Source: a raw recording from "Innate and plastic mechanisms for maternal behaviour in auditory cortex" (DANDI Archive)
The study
Pups away from the nest emit ultrasonic distress calls, and virgin female mice can come to retrieve them while co-housed with a mother and litter. The authors imaged calcium in excitatory or inhibitory neurons of female auditory cortex during tones, pup calls and calls made faster or slower, to ask how much sensitivity to calls is innate and how experience and oxytocin shape it.

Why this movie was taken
It is one of many recordings comparing sounds and stages of experience, not chosen for what it shows. This C57BL/6 virgin was co-housed while slowed calls were played, and imaged in vivo 24 h after she first retrieved pups. Tempo-morphed calls (changed interval between syllables) were played, but sound times are not stored. One grey two-photon panel shows a calcium indicator (type not recorded) in excitatory neurons; cells brighten as calcium rises with firing. The clip lasts 58.62 s, 230 frames about 0.26 s apart, from raw frames 233-466 of 820. A 5-frame running mean (1.3 s) and slight smoothing blur brief events; flickering grain is photon noise. Contrast is fixed; motion and bleaching are uncorrected. Scale is unknown, and the view may be rotated or mirrored.

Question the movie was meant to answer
Do excitatory neurons in this female's auditory cortex change their calcium signal while tempo-morphed calls are played, and if so, which cells and when?

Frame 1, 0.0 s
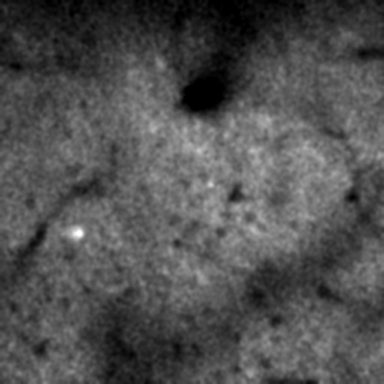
Excitatory neurons of this female's auditory cortex are mostly at a low, diffuse level of indicator signal. The grainy grey mesh is probably neuropil, the dendrites and axons of many labelled cells, in which few cell bodies stand out. Blood carries no indicator, so vessels appear as dark gaps: a large round one, probably a vessel diving through the cortex, and an elongated branch to one side. The smaller dark spots may be capillaries, unlabelled cells or nuclei that exclude the indicator.

In these neurons, spikes open voltage-gated calcium channels. Calcium rises within milliseconds but is cleared more slowly, so a burst leaves a brightening that outlasts it. Sound reaches these cells through thalamic and local cortical input, while inhibitory interneurons limit how many fire. Earlier work on maternal cortex suggests that experience and oxytocin shift this balance and strengthen responses to pup calls. Here the test is whether cells respond to calls with altered syllable timing, one day after this virgin first retrieved.

One compact body beside the elongated vessel is far brighter than its surroundings, and a fainter point lies near the triangular dark gap. Either could be active, or simply rich in indicator or unhealthy; only change over time can tell.

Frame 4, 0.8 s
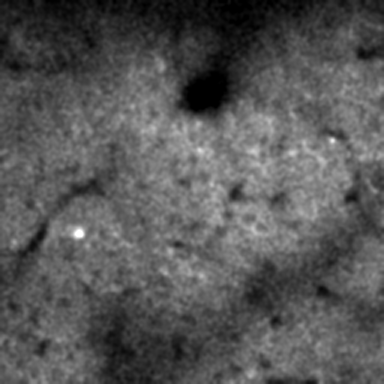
The cortex is moving slightly, so the imaging plane probably cuts through slightly different neurons and processes; for any single bright structure, a burst of firing is the weaker explanation. A small bright point appears against the short dark vessel segment on the far side of the triangular gap, faint at 0.5 s and clear by 0.8 s. On its own it could be calcium rising in a dendrite or a small part of a cell. But structures that calcium cannot alter change with it: the triangular gap narrows, a neighbouring dark spot gains definition, and thin curved processes come into view near the edge of the tissue. The fainter point by the triangular gap fades over the same interval, as expected if it is leaving focus.

The neuropil meanwhile brightens over most of the field, by about 6% since the first frame. Summed calcium entry into many dendrites and axons could do this, for instance during a sound or a moment of arousal. Settling focus could too, because the tissue is also sliding sideways by a small fraction of a cell width. The very bright body stays bright and looks more compact, which favours a steady indicator-rich or unhealthy cell, though less than a second cannot settle it.

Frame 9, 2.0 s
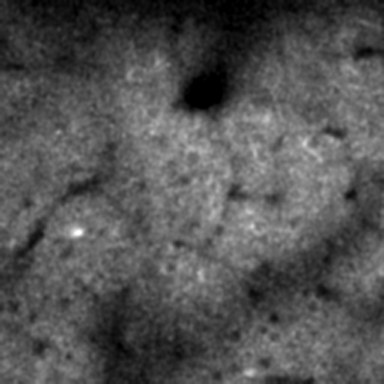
The neuropil's shared brightening is peaking and passing, while the tissue is probably still moving through the imaging plane; no single neuron shows a convincing burst. The mesh reaches about 6% above its usual level at 1.0-1.3 s and is back near that level by 2.0 s. So brief a rise and fall over most of the field would suit a pulse of activity in many dendrites and axons, but a passing focus shift is not excluded.

The bright point beside the short vessel segment stays clear until 1.5 s, dims at 1.8 s and is gone by 2.0 s. It therefore lasts about as long as the averaging window, so one or two raw frames could have produced it. Vessels change alongside it: a thin dark bridge now links the triangular gap to its neighbouring spot, probably one capillary coming into plane, while the curved processes near the tissue edge fade. Below that capillary, a ring-shaped cell body becomes clearer, its dark centre probably an indicator-free nucleus, but focus could explain this too. The very bright body dims and smears sideways by 2.0 s, which need not mean its calcium fell.

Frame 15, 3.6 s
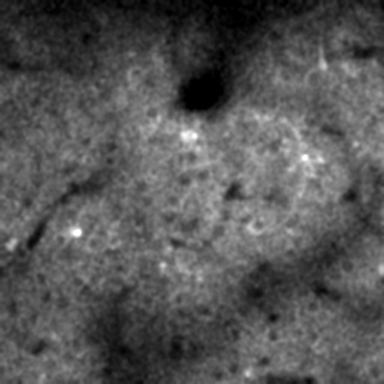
A few excitatory cells may now be firing, although a slightly different layer is probably coming into the imaging plane as well. A two-lobed body just below the diving vessel emerges at about 2.6 s, is clear by 2.8 s and stays bright to 3.6 s. From 3.1 s a point with short branches brightens near the short vessel segment, joined by a thin curved process, probably a dendrite or axon. A small body with a tapering process, perhaps a neuron with its dendrite, follows at 3.6 s.

Their staggered onsets and the first body's persistence would suit calcium transients in separate neurons. But the vessels change too: the triangular gap regains its shape, the capillary bridge fades and the short vessel segment blurs, while new dark spots sharpen below the two-lobed body. The shape of each cell's decay should help to separate the two. The original very bright body turns compact again, so its earlier smear was probably motion. After dipping to its lowest near 2.8 s, the neuropil brightens again by about 4% up to 3.6 s, so the cells are not rising entirely alone.

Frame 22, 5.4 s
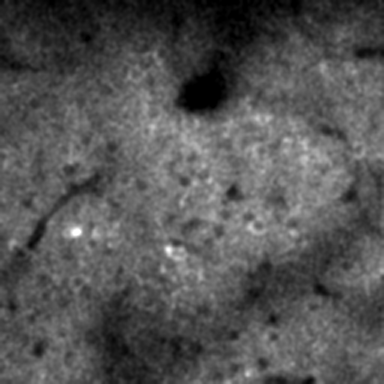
The neurons that lit up by 3.6 s lose their signal one after another, and for at least one of them calcium clearance now explains the loss better than drift. The tapering body brightens until 4.6 s and is nearly gone by 5.4 s. Allowing for the averaging, this is a sharp rise followed by a decay of about half a second, the shape expected when a burst loads a cell with calcium that is then pumped out. The branched point and its curved process peak at about 3.8-4.1 s and fade more slowly, as does a spot beside them. The two-lobed body under the diving vessel fades by 4.1 s and is lost by 4.6 s.

Focus still wanders: the elongated branch sharpens and the triangular gap becomes more compact, so drift may contribute, especially for the weaker structures. The neuropil brightens with the cells, to about 4% above its usual level at 4.1 s, and sinks back, which favours some shared activity.

From 4.9 s a pair of bodies brightens beside the dark slit: a compact one at its end and a ring-shaped one next to it.

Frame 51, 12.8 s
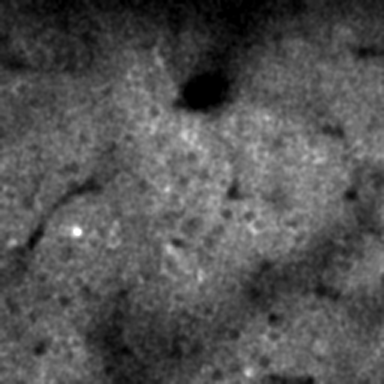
A pair of neighbouring bodies by the dark slit is probably firing strongly, giving the clip's best candidate so far for a real calcium response. The compact body at the slit's end and the ring-shaped body beside it flare together by 6.7 s, and a thin straight process running from the compact one, probably a dendrite, lights up with them. Spikes that open calcium channels in soma and dendrite together would do this. The ring dims by 8.4 s and the process fades, then both brighten again at 9.2 s; the bodies stay bright to 11.5 s and are nearly gone by 12.8 s. A process that returns with its cell suits renewed bursts better than drift. The ring's dark centre seems to fill only because the display saturates there.

The large vessels and triangular gap hold their places far better than before. Small dark spots still change, so the final fall may include some drift. A second small cell, toward the tissue edge beyond the triangular gap, appears by 9.2 s, brightens at 10.2 s and is gone by 11.5 s, perhaps a separate, briefer burst.

The neuropil shows no shared rise, so activity looks sparse. Without sound times, neither event can be tied to a call.

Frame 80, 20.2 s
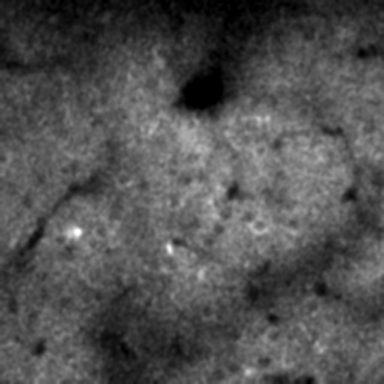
Activity among these excitatory neurons still looks sparse, with a few brief local brightenings but no shared rise in the neuropil. A short, elongated spot near the short vessel segment brightens at 14.1 s and has largely faded by 15.4 s; it could be a calcium transient in a dendrite or small cell part, or a brief pass through focus. A small point near a dark vessel far from it brightens and fades over the same interval.

The compact body at the end of the slit, the one that flared at 6.7 s, lights up again, this time with little signal from the ring beside it. It is bright at 18.4-18.9 s, nearly dark at about 19.5 s and bright again by 20.2 s. Two short brightenings at a place already seen to flare favour repeated small bursts, although the slit's length also varies and some drift is possible.

The two-lobed body below the diving vessel has returned and stays visible until 17.7 s, then dissolves as a thin capillary appears beside the short vessel segment, so focus probably explains its loss. Below the triangular gap, a ring-shaped cell keeps its dark centre and bright rim, more like resting indicator around a nucleus than a burst. The very bright body persists, supporting a steady, indicator-rich or unhealthy cell.

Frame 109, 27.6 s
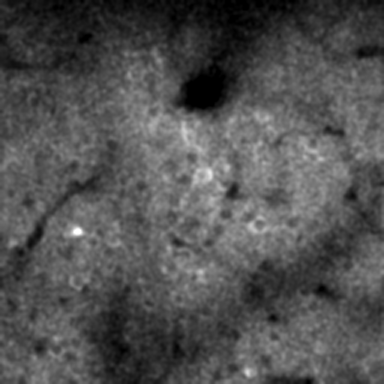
A neuron bordering the triangular gap has probably fired a brief burst, the clearest response so far. At 21.5 s its ring-shaped body flares and several fine processes radiating from it, probably dendrites, brighten too; by 22.8 s little remains. Allowing for the averaging, it rises within about one raw frame and decays over about 0.4 s, while the gap and the tissue around it change no more than usual. Calcium probably rose through soma and dendrites and was then cleared, while the dark centre fits a nucleus that excludes the indicator.

The compact body by the slit peaks again at 22.5 s, faintly joined by the ring beside it, and is lost by 24.1 s. A small body far from it, beyond the very bright body, flares briefly from 24.8 to 26.1 s.

A different ring-shaped neuron, slightly farther from the gap, then fires much as the gap cell did: it brightens abruptly by 26.4 s to about twice its resting signal, and is already falling at 27.6 s. Other rings sharpen a little, but its surroundings stay put, so a burst is likelier than focus. The neuropil shows no shared rise: activity here is sparse and staggered.

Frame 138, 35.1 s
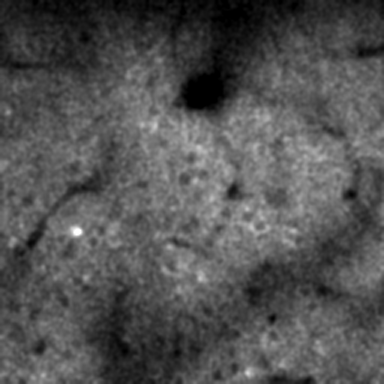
The ring-shaped neuron left uncertain at 27.6 s has probably just finished a burst. Its rim, and a bright process below the diving vessel, fade by 28.9 s while the triangular gap and the neighbouring dark spots keep their places. A dark, nucleus-like spot where its centre lay is visible at 35.1 s with little bright rim, which suggests the cell stayed near the plane while its calcium fell, though brief drift remains possible.

A small spot and attached short process beyond the dark slit brighten at 31.2 s and dim afterwards, perhaps a brief calcium rise in a small cell or dendrite.

The very bright body swells and brightens at 31.2-32.5 s, then shrinks back by 35.1 s. My earlier reading of it as steady was too firm: it may be an indicator-rich cell that still fires, although a small focus shift could also enlarge so bright an object. The neuropil again shows no shared rise, so no population response is evident.

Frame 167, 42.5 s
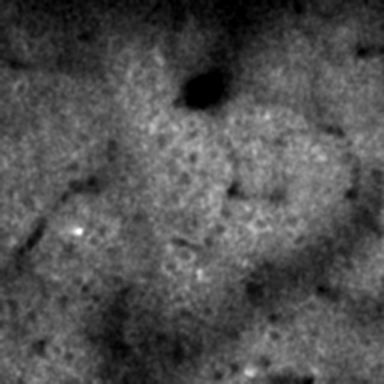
A small excitatory neuron just below the diving vessel may be mildly active, but the evidence is weak. Its bright rim appears around a dark, nucleus-like centre at 37.6 s, is still visible at 38.9 s, shrinks to a faint patch by 39.9 s and is gone by 41.2 s. It brightens gradually and modestly, without the sharp rise and tail of a burst, and it does so just after the tissue slips and blurs at about 36-37 s. Returning focus could therefore explain its appearance as well as calcium. It lies close to where the two-lobed body came and went, but I cannot tell whether they are the same.

Focus still wanders: the capillary bridge is lost at 37.6 s and returns. By 42.5 s two ring-shaped cells below the dark slit show clear, dark centres and modest rims, more like resting neurons coming into focus than firing ones.

The very bright body does not repeat its swelling. The neuropil does change: it rises together over the whole field, by about 4% at 40.4-41.0 s, and falls back by 42 s. This is a small but shared event, perhaps a pulse of input to many dendrites and axons.

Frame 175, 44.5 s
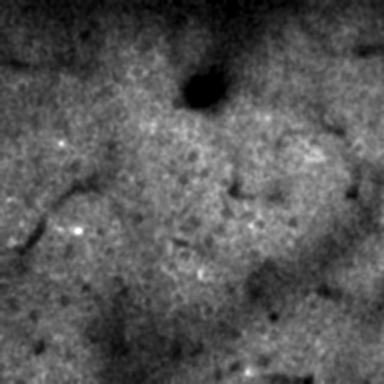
The neuropil brightens together across the whole field, by about 5% between 43.0 and 44.5 s, so input or activity is probably rising in many dendrites and axons at once. In visual cortex such neuropil signal reflects the summed activity of many axons and dendrites and is coherent over at least 200 micrometres (PMC5519560). The tissue barely slides meanwhile, although a small change of depth cannot be excluded.

A small point across the elongated vessel from the very bright body is absent at 43.8 s but distinct at 44.3 and 44.5 s. Calcium entering a dendrite or small part of a cell could do this, yet one or two raw frames could also produce it. A patch near the short vessel segment, already faintly bright, strengthens by 44.5 s, in step with the neuropil.

Some focus change is present: the vessel's upper part becomes smoother and more continuous by 43.8 s, then the dark slit shortens. Of the two ring-shaped cells below the slit, one loses its clear dark centre while the other keeps it, supporting my view that focus brought them into view. The very bright body does not swell again.

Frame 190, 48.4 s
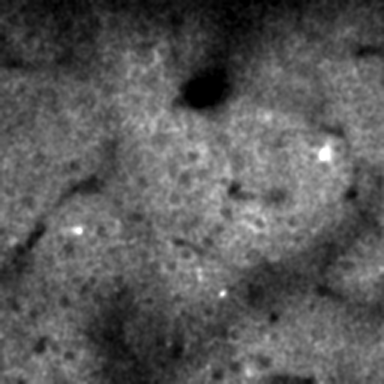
The neuropil brightens as a whole a second time, and a neuron beside the short vessel segment probably begins a strong burst within this wider rise. The first rise peaks at 45.1 s, about 6% above the usual level, and is over by 46.1 s; the second starts by 47 s and reaches about 7% at 48.4 s. Many dendrites and axons are therefore probably active together, though the tissue is also beginning to shift.

The neuron's compact body is absent at 47.6 s but by 48.4 s rivals the very bright body, as expected if a volley of spikes fills it with calcium. The triangular gap and vessel segment keep their places, but the segment's thin side arm fades and the slit lengthens, so a focus shift may contribute. A second, tiny point beyond the slit appears over the same interval.

The weaker patch near this neuron had faded by 45.8 s, so the flare is a new event. The point across the elongated vessel is also gone by then, after about one averaging window. Between 45 and 47 s several other small bodies scattered through the tissue brighten briefly. Below the triangular gap, the ring-shaped cell's rim strengthens from 45.1 s around a still-dark nucleus, perhaps modest activity or better focus.

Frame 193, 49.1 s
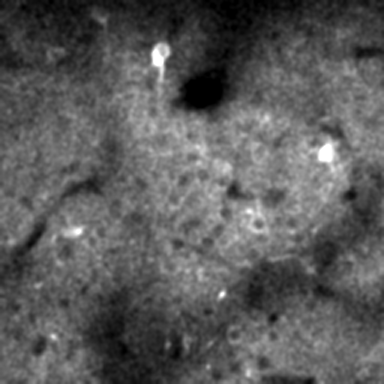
The excitatory network as a whole is probably at its most active so far: the neuropil brightens across every part of the field, by about 9% at 48.6-48.9 s, and individual neurons flare with it. The vessels stay dark and gain contrast as the tissue brightens, which suits real indicator signal. A sound, arousal or a body movement could each recruit cells together; the tissue does slide slightly now, so movement is part of the event whether or not it is the cause.

A second excitatory neuron, beside the diving vessel, joins in. At 48.4 s only a faint patch lies there; at 48.6 s a rounded cell body with a process, probably a dendrite, appears fully formed, and both brighten to 49.1 s. The cytoplasm is brightest on the process side, and the dimmer round centre is probably a nucleus that excludes indicator. Spiking would raise calcium in soma and dendrite together, but drift could reveal both at once: the slit breaks up, the very bright body smears again, and thin processes emerge near the tissue edge.

The neuron by the short vessel segment stays bright and enlarges, gaining a faint tail. The near-coincident onsets, on top of the neuropil rise, favour shared input over unrelated bursts.

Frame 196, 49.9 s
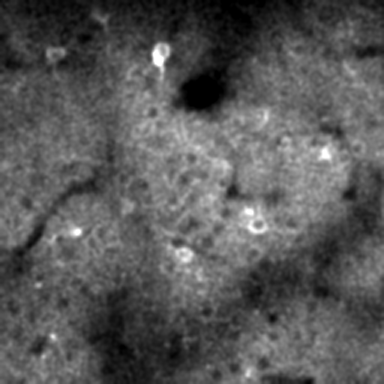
The shared episode continues, with more neurons probably firing while the neuropil is still raised, by about 8% at 49.2 s and 5% by 49.7 s. The ring-shaped neuron below the triangular gap is one of them. From 49.1 to 49.9 s its rim brightens steadily around a still-dark nucleus, a fine process stretches from it toward the gap, probably a dendrite, and a small body beside it brightens too. The gap barely changes, which favours rising calcium over focus and supports the modest activity suspected at 48.4 s. A ring-shaped cell near the tissue edge also about doubles its signal.

Another ring-shaped neuron, by the dark slit, appears only at 49.9 s. It lies where a ring flared beside the compact body at 6.7 s, but the compact body itself stays dark this time. So abrupt an onset suits a burst, though one raw frame could produce it.

The neuron by the short vessel segment shrinks from 49.7 s, and its faint tail goes. Calcium clearance could explain this, but focus is shifting: the thin process at the tissue edge fades, the elongated vessel becomes continuous and the very bright body turns compact. The neuron by the diving vessel stays bright through this, so a burst remains plausible although its process dims.

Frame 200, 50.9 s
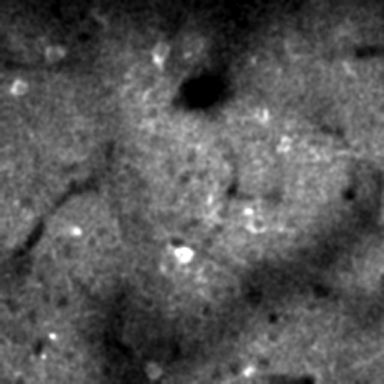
The ring-shaped neuron by the dark slit has probably entered a strong burst, which strengthens the case made at 49.9 s: it is no longer a one-frame event. Its signal more than doubles within three frames and stays level to 50.9 s, while the slit holds its place beside it. Its dark centre vanishes because the display saturates, and the compact body that led the flare at 6.7 s takes little part, so this is not the same pattern of activity.

The neuron beside the diving vessel dims steadily, its base and stump of process last. A fainter cell nearby, toward the tissue edge, remains recognisable, so calcium clearance is plausible. The neuron by the short vessel segment is lost by 50.7 s, and the ring below the triangular gap breaks up by 50.9 s. The gap thins too and the fine mesh softens, so drift may hasten both losses.

Another ring-shaped neuron, toward the tissue edge, appears at 50.7 s and brightens, perhaps starting to fire. The neuropil is still raised, about 6% above its usual level at 50.2-50.4 s, and begins to fall by 50.9 s. Many cells thus fire in one episode, each with its own onset, rather than one at a time in a quiet network.

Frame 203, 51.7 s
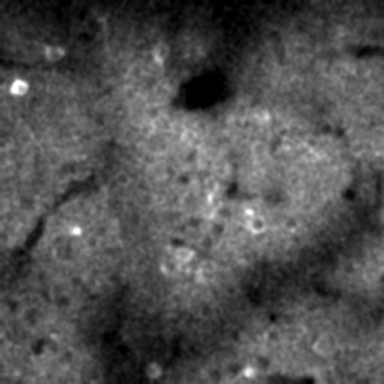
The ring-shaped neuron by the dark slit has ended its flare, dropping sharply by 51.2 s and settling by 51.7 s to a pale ring. The slit and the cell's outline remain, so the cell was not simply lost from view. A plateau of about one averaging window, a sharp fall and a short tail are what the averaging makes of a single quick calcium rise decaying over roughly half a second. The suddenness therefore does not argue against firing; it means one brief burst rather than a sustained one. The gap-bordering cell at 21.5 s had the same profile.

The ring-shaped neuron toward the tissue edge is now another good firing candidate: its rim brightens in steps to 51.7 s while a neighbouring cell barely changes, as expected if spikes are loading it with calcium.

Below the triangular gap, the other ring regains a complete rim and dark nucleus as nearby dark spots sharpen, so drift probably caused its break-up at 50.9 s. The neuron beside the diving vessel fades further, but so does its fainter neighbour, which weakens calcium clearance as the explanation. The neuropil has fallen from its shared peak to slightly below its usual level, so the episode is ending.

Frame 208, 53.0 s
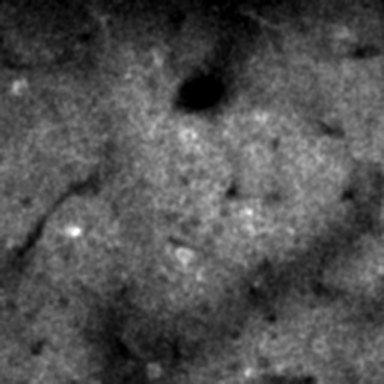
The ring-shaped neuron toward the tissue edge is losing its signal, as expected if it has fired twice in quick succession and is clearing calcium, though drift may help. Its rim rises in two steps, at 50.7 and 51.5 s, stays bright to 52.5 s, then dims sharply by 53.0 s around a centre that remains darker, as an indicator-excluding nucleus would. The sharp fall comes about one averaging window after the second step, so a second brief burst explains it. Its neighbour, which had itself brightened at about 49.2 s, is gone by 52.2 s as the dark line between them softens.

Focus also changes elsewhere: curved processes emerge near the tissue edge, the dark slit thins and the very bright body smears sideways again. The ring below the triangular gap fades into the mesh by 52.7 s while the gap persists, so its loss could be falling calcium, drift or both.

The ring-shaped neuron by the slit brightens again at 52.5 s, to about half its earlier level, and holds this to 53.0 s, which suits a weaker second burst better than resting indicator. The neuropil stays slightly below its usual level, with no shared rise.

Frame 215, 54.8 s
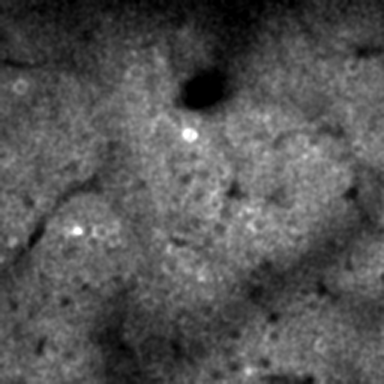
The small neuron just below the diving vessel is probably firing strongly, though drift may exaggerate it. It is already a faint, dim-centred ring from 53.0 to 53.8 s, then by 54.3 s is filled and bright, rivalling the very bright body through 54.8 s. Spike-driven calcium entry would brighten a cell already in view like this, but a plane shifting from its nucleus into cytoplasm would also fill the centre. It lies where the two-lobed body shone at about 3.3 s, so it is probably the same cell active again.

The plane certainly moves: around 53.8-54.3 s the tissue slips back sideways, a curved capillary replaces a dark spot near the short vessel segment, and small rings with modest rims, probably resting neurons, emerge beside the very bright body. The ring by the slit stays at about half its flare until 53.5 s and is nearly lost by 53.8 s. So abrupt a loss, about one averaging window after it rose, fits the end of a brief burst, with drift perhaps adding to it. The neuropil shows no shared rise beyond a return to its usual level.

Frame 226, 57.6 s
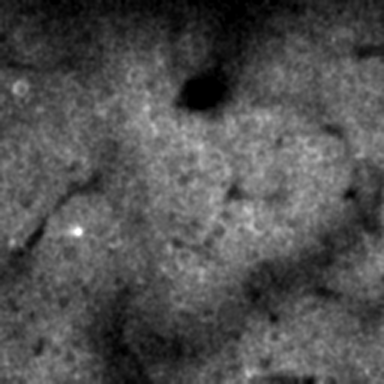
The neuron just below the diving vessel has probably ended its burst and is clearing calcium. It dims stepwise from 54.8 s, showing two lobes at 55.3 s, and leaves only a faint patch by 56.6 s, while the triangular gap keeps its shape. Those lobes strengthen the case that it is the two-lobed body seen early on. Drift may still hasten the loss, because the curved capillary near the short vessel segment breaks up and a dark spot returns.

Three other structures brighten close together, by 55.0-55.3 s: a ring-shaped neuron beside the very bright body, the compact body at the end of the slit and the ring-shaped neuron toward the tissue edge. The last two have each flared before in exactly these places, so renewed bursts, perhaps from shared input, explain them better than one brief movement. All fade within about a second and a half, the compact body leaving a trace to 57.1 s. The edge ring brightens faintly a third time from 57.3 s, either another small burst or wandering focus.

The neuropil rises only slightly here, by about 2% and mainly over part of the field, so this is a much weaker shared event than the one at 48-51 s.

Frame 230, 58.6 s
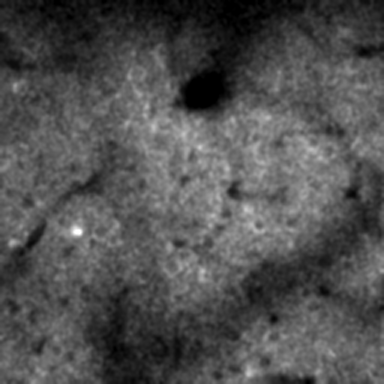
No excitatory neuron starts a convincing new burst in this last second; one weak event ends while the imaging plane probably drifts. The ring-shaped neuron toward the tissue edge stays a complete ring until 58.1 s, then dims to a partial rim by 58.6 s. The end of a small burst would do this, but the middle of the elongated vessel fades over the same interval and the curved capillary near the short vessel segment softens. Small rings with modest rims, probably resting neurons, re-emerge beside the very bright body, and a dark-centred ring sharpens below the triangular gap, as a focus shift would produce. The very bright body stays bright, and the neuropil shows no shared rise.

Across the clip, neurons probably fired brief bursts, some alone and many together. The clearest single cells are the one bordering the triangular gap at 21.5 s and its neighbour at 26.4 s, each rising sharply and decaying in about half a second while its surroundings held still. The clearest shared event is at 48-51 s, when the neuropil rose by about 9% and many cells flared. Without sound times or motion correction, none can be attributed to the tempo-morphed calls.

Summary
Sound reaches auditory cortex excitatory neurons through thalamic and local input. Spikes open calcium channels, so a burst brightens a cell until calcium is cleared, while inhibition is known to keep such firing sparse. For most of the clip the neurons stayed dim within a diffuse mesh, probably neuropil, and a few fired one at a time. A pair of bodies by the dark slit flared at 6.7 s and 9.2-11.5 s; the compact one flared again at 18-23 s and 55 s. A cell bordering the triangular gap fired at 21.5 s and its neighbour at 26.4 s.

The neuropil also rose together, by about 6% at 1 s, 4% at 4 s and 41 s, 6% at 45 s and 9% at 49 s. In the last rise (48-51 s) many cells flared within three seconds, beside the short vessel segment, by the diving vessel, below the gap and by the slit. The tissue slipped slightly then and in the first two seconds, so focus contributes. A cell below the diving vessel fired at 54.3-54.8 s.

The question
Partly. Some excitatory neurons very probably changed their calcium signal. The best cases are the cell at the triangular gap (21.5 s) and the ring near it (26.4 s). Each rose abruptly and decayed in about half a second while its surroundings stayed unchanged. The pair by the slit is also strong, because it flared repeatedly and its process lit up with it. The cells at 48-51 s are plausible but coincide with movement, and the rim below the diving vessel at 37.6 s is weak. Whether any of them answered the tempo-morphed calls cannot be told at all: sound times are missing and spontaneous firing would look the same. Shared neuropil rises of 5-7% also occur in recordings of this female before co-housing and of a never-co-housed virgin, both hearing normal calls, so they do not by themselves show an effect of experience.

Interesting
1. Neuropil and many cells rose together at 48-51 s as the tissue slipped. They could share sound-driven input, or reflect arousal or movement: brief body twitches can be spontaneous or sound-triggered, and some auditory cortex neurons follow them (PMC13326863). Timing is certain, cause is not. Motion-corrected traces aligned to sounds, pupil size and locomotion would separate these.

2. By the slit, a compact body and a ring flared together at 6.7 s, but the compact body fired nearly alone at 18.7 s, and a ring there without it at 50.7 s. They are probably separate neighbouring neurons with partly shared input. Confidence is moderate. A volume scan would show whether the compact body is a second soma or a dendrite.

3. The very bright body persists throughout yet swelled at 31.2-32.5 s with little change in the neuropil. It could be an indicator-overloaded neuron that still fires. Persistence is certain, firing is not. A calcium-independent second fluorophore would expose focus changes, and targeted patch recording would show spikes.

